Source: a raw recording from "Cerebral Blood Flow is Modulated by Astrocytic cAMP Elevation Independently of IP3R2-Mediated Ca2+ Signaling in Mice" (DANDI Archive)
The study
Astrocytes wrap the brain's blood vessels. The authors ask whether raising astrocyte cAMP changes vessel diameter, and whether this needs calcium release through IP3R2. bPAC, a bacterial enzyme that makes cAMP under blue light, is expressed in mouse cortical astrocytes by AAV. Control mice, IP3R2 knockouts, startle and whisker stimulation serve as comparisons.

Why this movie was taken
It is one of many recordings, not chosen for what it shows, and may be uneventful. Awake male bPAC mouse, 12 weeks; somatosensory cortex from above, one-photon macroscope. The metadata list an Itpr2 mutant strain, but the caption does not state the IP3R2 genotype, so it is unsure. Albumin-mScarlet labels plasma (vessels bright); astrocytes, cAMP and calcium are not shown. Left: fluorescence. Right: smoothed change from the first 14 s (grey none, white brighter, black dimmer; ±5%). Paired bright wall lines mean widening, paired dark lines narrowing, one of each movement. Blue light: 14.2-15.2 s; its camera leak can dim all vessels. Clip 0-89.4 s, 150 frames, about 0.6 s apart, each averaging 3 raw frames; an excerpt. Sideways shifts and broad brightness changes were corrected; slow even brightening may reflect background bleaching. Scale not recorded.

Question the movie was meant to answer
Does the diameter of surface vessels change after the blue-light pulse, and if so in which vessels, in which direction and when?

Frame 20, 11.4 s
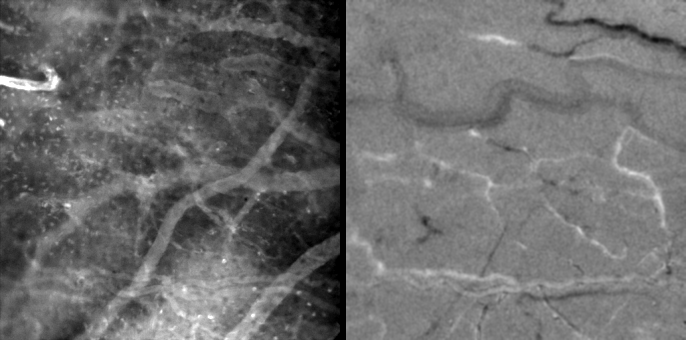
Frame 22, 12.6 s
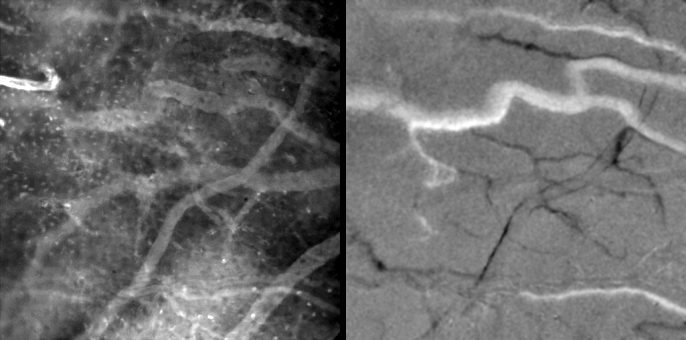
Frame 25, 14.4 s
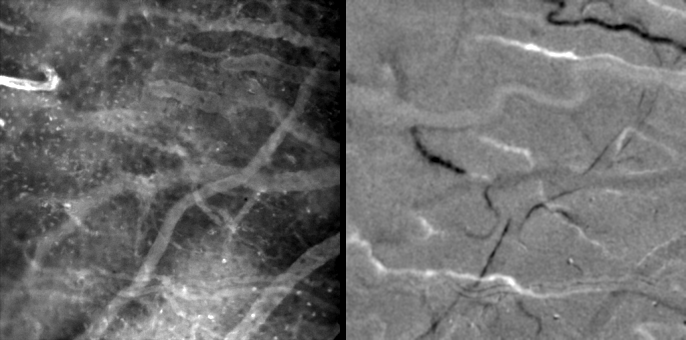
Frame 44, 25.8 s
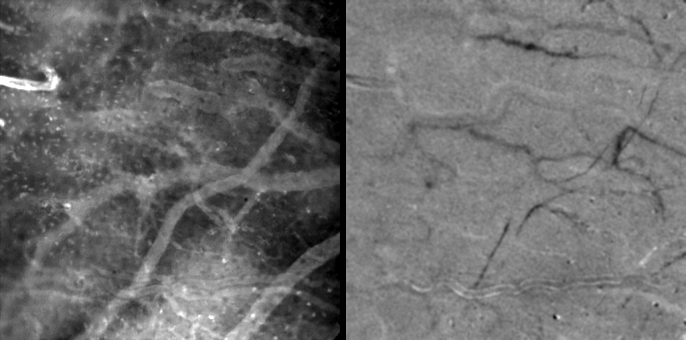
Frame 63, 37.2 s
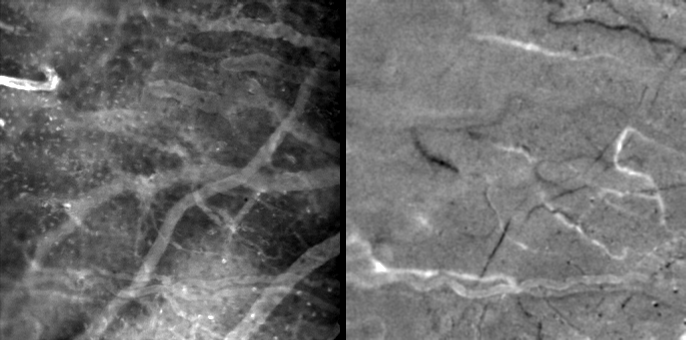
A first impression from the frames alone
Small vessels alternate between two recurring network states, as if blood composition oscillates across the whole network. Seen: in one state the winding vein and Y-shaped vessel are plasma-bright while the fine central and hairpin branches are neutral or dark (27.6, 30.6, 40.8, 73.8, 76.2, 78.6, 81.6 s; 76.2, 78.6 and 81.6 s look almost identical). In the other state the central and hairpin branches and a beaded upper vessel are bright while the winding vein and its tributary are dim or dark (11.4, 37.2, 43.2, 57.6, 61.8, 84.0 s; the tributary is not dark at 11.4 s). Neighbours take fixed, often opposite phases, which a global brightness or focus change would not produce. Known: red cells split unevenly at branch points, and network models can oscillate without any change of vessel tone. Inference: red cells may be redistributed periodically between parallel paths, either by the network itself or by breathing or pulse pressure. It was present before the light, so cAMP is not needed. Sampling every 0.6 s may alias a faster rhythm, but averaging three raw frames should weaken such an alias.

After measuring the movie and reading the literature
Pulses of altered blood travel through small vessels
In one recording of one awake mouse, small vessels over the brain brighten and dim about every 2.9 seconds, each keeping its own place in the cycle, and in one vessel the change moves along as a travelling pulse, possibly blood richer and then poorer in plasma.

Three limits come first. The raw frames, exposure time and breathing or heartbeat records were unavailable, so a faster rhythm folded down by the 5 Hz camera cannot be excluded; a phase-slope test meant to settle this was inconclusive. Red cells were not labelled, so blood composition is inferred from plasma brightness. And the full pattern was seen in one movie of six.

What is seen holds up. At the frames the first reader listed, the winding vein, its tributary and the Y vessel are bright in 7 of 7 frames of one state and in 0 to 1 of 6 of the other; the lower central branch, right hairpin, beaded and lower-left vessels do the reverse, 0 of 7 and 6 of 6. The rhythm is about 0.35 Hz. Of 40 sites picked only for strong variation, 27 show it, and 586 of 780 pairs are locked above chance. Phases relative to the vein are stable and survive removal of local background, which oscillates oppositely partly because broad brightness was divided out.

'Two states' simplifies it. Four of 11 vessels sit clearly between the two groups. In the lower vessel, bright stretches reach a point about 225 px along after 0.6-1.3 s in 13 of 18 events, against at most 7 in shifted data; three events fitted a backward lag and two a longer one. Travel was not shown in other vessels.

The best account is plasma-rich and red-cell-rich blood carried by flow, with phases set by transit and uneven splitting. Mechanism and driver are untested. Moving calibre change could look alike in such narrow vessels. An upstream or blood-pressure rhythm is more likely than self-generated oscillation; artery width shared the rhythm at one of two sites.

Could processing create it? Three-frame averaging cannot by itself create locked, vessel-specific phases, but 5 Hz sampling could disguise a faster pulse, and averaging does not weaken rates near 5 or 10 Hz already folded. The 90 s excerpt limits how stable the phases can be called.

It was present before the light, so cAMP is not needed. The same mouse's other movie shows it at 0 of 40 sites; two control mice have a weaker form at 8 and 12 of 40; the other two have 0 and 1.

The source paper was not found. The nearest paper opened is a model of such oscillations (PMC9270315); in awake mouse cortex single-capillary red-cell spacing is 1/f-like (PMC8282088). What may be new is a stable phase pattern across small vessels, from a single recording. It needs raw fast imaging with red cells and breathing recorded.

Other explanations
1. Alias of breathing or heartbeat, about 0.17. Raw rate 5 Hz. Averaging three frames does not weaken rates already folded by the camera: 4.65, 5.35 or 10.35 Hz all appear at 0.35 Hz, with overall gain 0.03-0.07 at full exposure but 0.58-0.86 at 50 ms; breathing at 2-3 Hz passes at 0.11-0.21. An alias of a moving pattern would itself look like a moving front, so fronts count against it only through the implausibly fast flow it would need; scale is unknown and the phase-slope test did not settle it. Frequency stability within 0.29-0.42 Hz would need a rate steady to within about 0.1 Hz, unlikely for an awake heart or breath (inference).
2. Moving calibre change or conducted vasomotion in the small vessels, about 0.17: width and brightness cannot be separated in them.
3. Focus, brain motion or pressure-driven movement, about 0.06: residual in-plane motion is 0.03-0.06 px SD, but its coherence with the vein reaches 0.79. It does not explain filled advancing stretches, but a shared breathing or pressure driver is possible; out-of-plane motion was not measured.
4. Flat-field division, under 0.03: background is in antiphase (SD 0.39%); phases survive ring subtraction.
5. Astrocyte cAMP as the cause, under 0.02: present before the light.

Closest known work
Nearest opened: PMC9270315 (passages), a model in which uneven red-cell splitting in a three-node loop gives self-sustained haematocrit and flow oscillation. It cites in vivo (Kimura 1996, tumour), in vitro (Forouzan 2012) and model (Kiani 1994) reports, not opened. Same: spontaneous composition oscillation in linked vessels. Different: theory, tumour motivation.
PMC8282088 (passages): awake mouse cortex; single-capillary red-cell spacing fluctuates 1/f-like; tissue oxygen has a 0.1-0.3 Hz component. Different: no narrow red-cell rhythm in the passages read, no phase relations across vessels.
PMC11931294 (passages): locomotion lowers haemoglobin in draining and meningeal veins; event-driven, not rhythmic.
PMC10487464 (passages): same imaging, diameter only.
PMC6099526 (abstract only): human cortex, 0.1 Hz oscillations with continuous phase variation; slower, tissue level.
Left as new: stable vessel-by-vessel phases of a roughly 0.35 Hz brightness rhythm over awake mouse cortex, in one movie.

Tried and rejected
Strict two-state reading: four vessels are clearly intermediate. My earlier comparison of one complex mode (0.77) with one real mode (0.57) is dropped as proof: a complex mode has more freedom, and two real modes together reach 0.79.
First transit test allowed mostly positive lags; repeated with symmetric lags and shifted controls.
Chance locking: exceeded by all 11 sites compared with the vein, but the artery wall also exceeds its level (0.46 against 0.31), and in every other movie more than 5% of pairs exceed the shuffled level, so weak shared locking is not specific.
Background division: survives ring subtraction. Phase-slope test for aliasing: inconclusive. Travel along winding vein: about 40 deg without clear gradient; hairpin path: phase jumps where signal is weak. Display limit: at most 1% of samples above 4.9% in site traces. Searches for mouse blood-pressure waves found nothing usable.

